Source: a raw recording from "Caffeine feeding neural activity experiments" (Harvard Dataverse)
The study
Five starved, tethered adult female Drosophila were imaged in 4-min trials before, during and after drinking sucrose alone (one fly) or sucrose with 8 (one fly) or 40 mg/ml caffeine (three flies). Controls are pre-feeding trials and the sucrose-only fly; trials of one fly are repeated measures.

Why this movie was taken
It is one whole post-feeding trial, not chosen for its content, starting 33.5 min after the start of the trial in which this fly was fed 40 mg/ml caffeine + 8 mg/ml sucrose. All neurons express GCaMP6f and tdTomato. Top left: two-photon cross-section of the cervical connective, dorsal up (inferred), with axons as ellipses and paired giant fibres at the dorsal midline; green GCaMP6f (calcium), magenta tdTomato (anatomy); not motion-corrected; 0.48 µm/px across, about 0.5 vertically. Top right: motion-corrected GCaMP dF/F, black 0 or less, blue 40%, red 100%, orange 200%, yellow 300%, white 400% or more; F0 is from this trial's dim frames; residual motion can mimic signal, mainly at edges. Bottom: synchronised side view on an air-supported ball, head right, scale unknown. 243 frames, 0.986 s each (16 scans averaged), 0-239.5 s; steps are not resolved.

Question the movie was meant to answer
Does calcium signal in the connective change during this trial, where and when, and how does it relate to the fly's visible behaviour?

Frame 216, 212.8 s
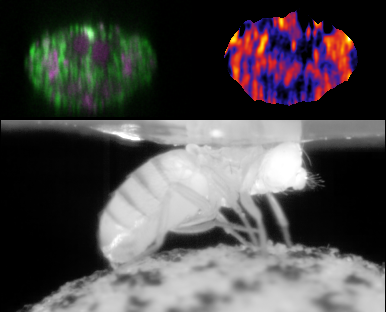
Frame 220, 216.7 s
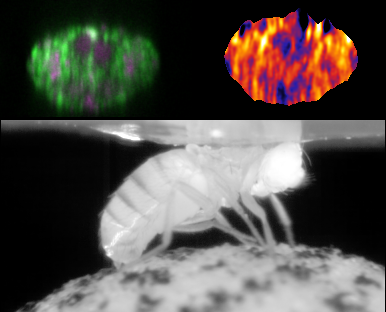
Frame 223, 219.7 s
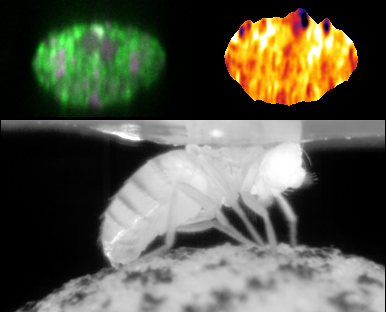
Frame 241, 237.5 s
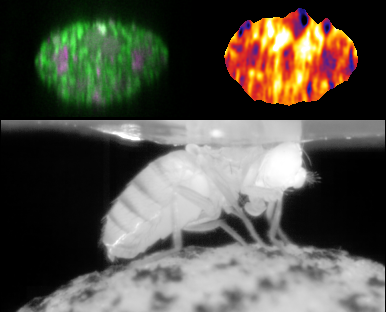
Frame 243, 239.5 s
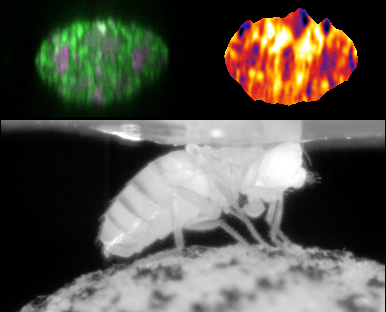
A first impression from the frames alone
Two sets of tdTomato-rich, GCaMP-poor axons recover in opposite ways: lateral tracts first, giant fibres last. Seen: before the surge both sets look rich in tdTomato and poor in GCaMP. By 232.6-239.5 s the lateral tracts have fallen to the lowest dF/F and their tdTomato again dominates. The giant-fibre profiles stay near the display limit, with GCaMP as bright as their neighbours. Inference: both sets start with a dim GCaMP baseline, so that alone cannot explain the giant fibres' persistence. Axon calibre, calcium pumps and buffers, gap-junction coupling or lasting depolarisation could differ between them.

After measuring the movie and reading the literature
Giant fibres stay calcium-loaded; lateral bundles clear first
In one calcium wave in one caffeine-fed fly, both giant escape axons still held about 70% of their extra calcium signal 12 seconds after their peak while two side bundles held 23-28%; the giant-fibre half is already in the source paper, and the cause is untested.

This rests on one wave in one fly. Of the four other movies opened, none has a wave, so the decay contrast could not be repeated. Axon calibre, firing and voltage were not measured; every statement about cause is untested.

What is seen is solid within that wave. The connective's calcium signal peaked at frame 228. Twelve frames after their own peaks, both giant fibres still held 69% of their rise, both lateral tracts 28% and 23%, and the whole section 46%. The contrast survives shifted regions, division by bleed-corrected tdTomato, and reading the authors' own motion-corrected panel. It also exceeds the general dorsal-to-lateral gradient: the giant fibres sit 0.16-0.21 above, and the lateral tracts 0.16-0.17 below, what their position predicts. Removing stray neighbouring light makes the giant fibres more persistent.

Several measurements narrow it. The lateral tracts are among the fastest areas, not the single lowest; 20 of 788 distant windows match the left one and 2 of 918 the right. Display clipping exaggerated the left tract's contrast with its ring, 0.41 falling to 0.36 against 0.28 in the tract. A few smaller dorsal spots persist as well as the giant fibres. The movie ends before the giant fibres reach half-decay, so 'recover last' is an extrapolation. Binning, averaging and a single optical section blend fine axons and blunt contrast, but are unlikely to drive two paired structures apart symmetrically.

One premise is wrong. The lateral tracts are not poor in GCaMP: their resting green matches their neighbours, and they look magenta because tdTomato is about twice as strong. Only the giant fibres are green-dim. This holds in this movie and in four of four others, two further flies. The argument that two equally dim sets diverge therefore fails, although baseline still cannot explain the persistence, because it cancels from the fraction remaining.

Why they differ is open. A large axon with little membrane for its volume could clear slowly. But the giant fibres also start late (10% at frames 219-221, against 214-215 laterally) and peak later, so later or lasting drive is equally likely. Their half-rise merely ties with ventral tissue, motion coincides with onset, and a filter model could not decide.

The source paper, PMC9411199, already reports that giant fibres were last to become active and sustained activity for longer, citing Fig. 4h-j. What remains, not found in the passages read, is the fast clearing of the lateral tracts. They may be the sensory ascending bundles described by connectomics, an inference. If those are fine axons, calibre could explain them too. The larger half is published; the new half is modest.

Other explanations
- Later or continuing drive of GFs (firing, depolarisation, coupling): about 40%. For: late onset, steep rise, peak 2-3 frames later. Against: no voltage record; half-rise (f224) equals that of ventral tissue.
- Regional gradient: partial cause, about 50%. For: rho -0.41 with distance from midline; dorsal tissue keeps 0.54. Against as sole cause: position residuals +0.16 / +0.21 and -0.16 / -0.17.
- Low F0 inflating dF/F: contributes to GF colour, but F0 cancels from fraction remaining; about 10% as main cause.
- Neighbouring light: present (slope 0.33 L, 0.15 R), but subtracting it raises GF persistence to 0.79 / 0.74; about 5%.
- Motion or focus: shifts up to 11 px at f214-219, about 1 px at f243; late bleed-corrected red 0.93-1.02 of baseline; about 5% for the decay. The motion falls on the onset, so onset times are less secure.
- Indicator saturation in GFs: about 15%, not excluded (peak dF/F about 5, lateral about 3).
- Display processing: 3x3 binning, smoothing, 16-scan averaging and a single optical section mix fine axons and neighbours. They blunt contrast and could hide fast axons inside a ROI, but cannot readily make both sides diverge. 8-bit clipping affected LatL's ring only among the six regions checked.

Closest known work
- PMC9411199 (opened) is the nearest: same experiment, same late and prolonged GF activity. Left as new: fast clearing of the lateral tracts relative to surroundings, and decay numbers; 1 wave only.
- PMC12222017 (opened, passages): sensory ascending axons form two primary and two smaller bundles in the neck connective; candidate identity, no calcium.
- PMC5818553 (opened, passages): fly motor terminals differ in GCaMP decay through clearance (PMCA, mitochondria); membrane-targeted indicator suggested surface-volume ratio did not contribute significantly to their frequency differences. Same kind of phenomenon, other cells, and a caution against calibre.
- PMC3236231 (search result only, not opened): repeated loss of K+ homeostasis in fly brain; a lead only.

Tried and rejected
- Onset order as support for 'GF last': at 10% GFs are latest of 13 regions (f219-221 against 214-218), but half-rise f224 ties with ventral tissue and GF and LatR pixels share the same median half-rise percentile (46th). Only early onset and peak time support it.
- Red level as general predictor of fast decay: weak (rho -0.19 left, -0.36 right, +0.05 overall).
- Unmixing with c = 0.5 gave zero or negative GF baselines; GF plateau fits were ill-conditioned; single-exponential GF tau (about 29 s) extrapolates past the data.
- Low-pass model did not separate slow clearance from late drive.
- Searches on calibre and decay, GF calcium imaging, spreading depolarisation: no direct match.

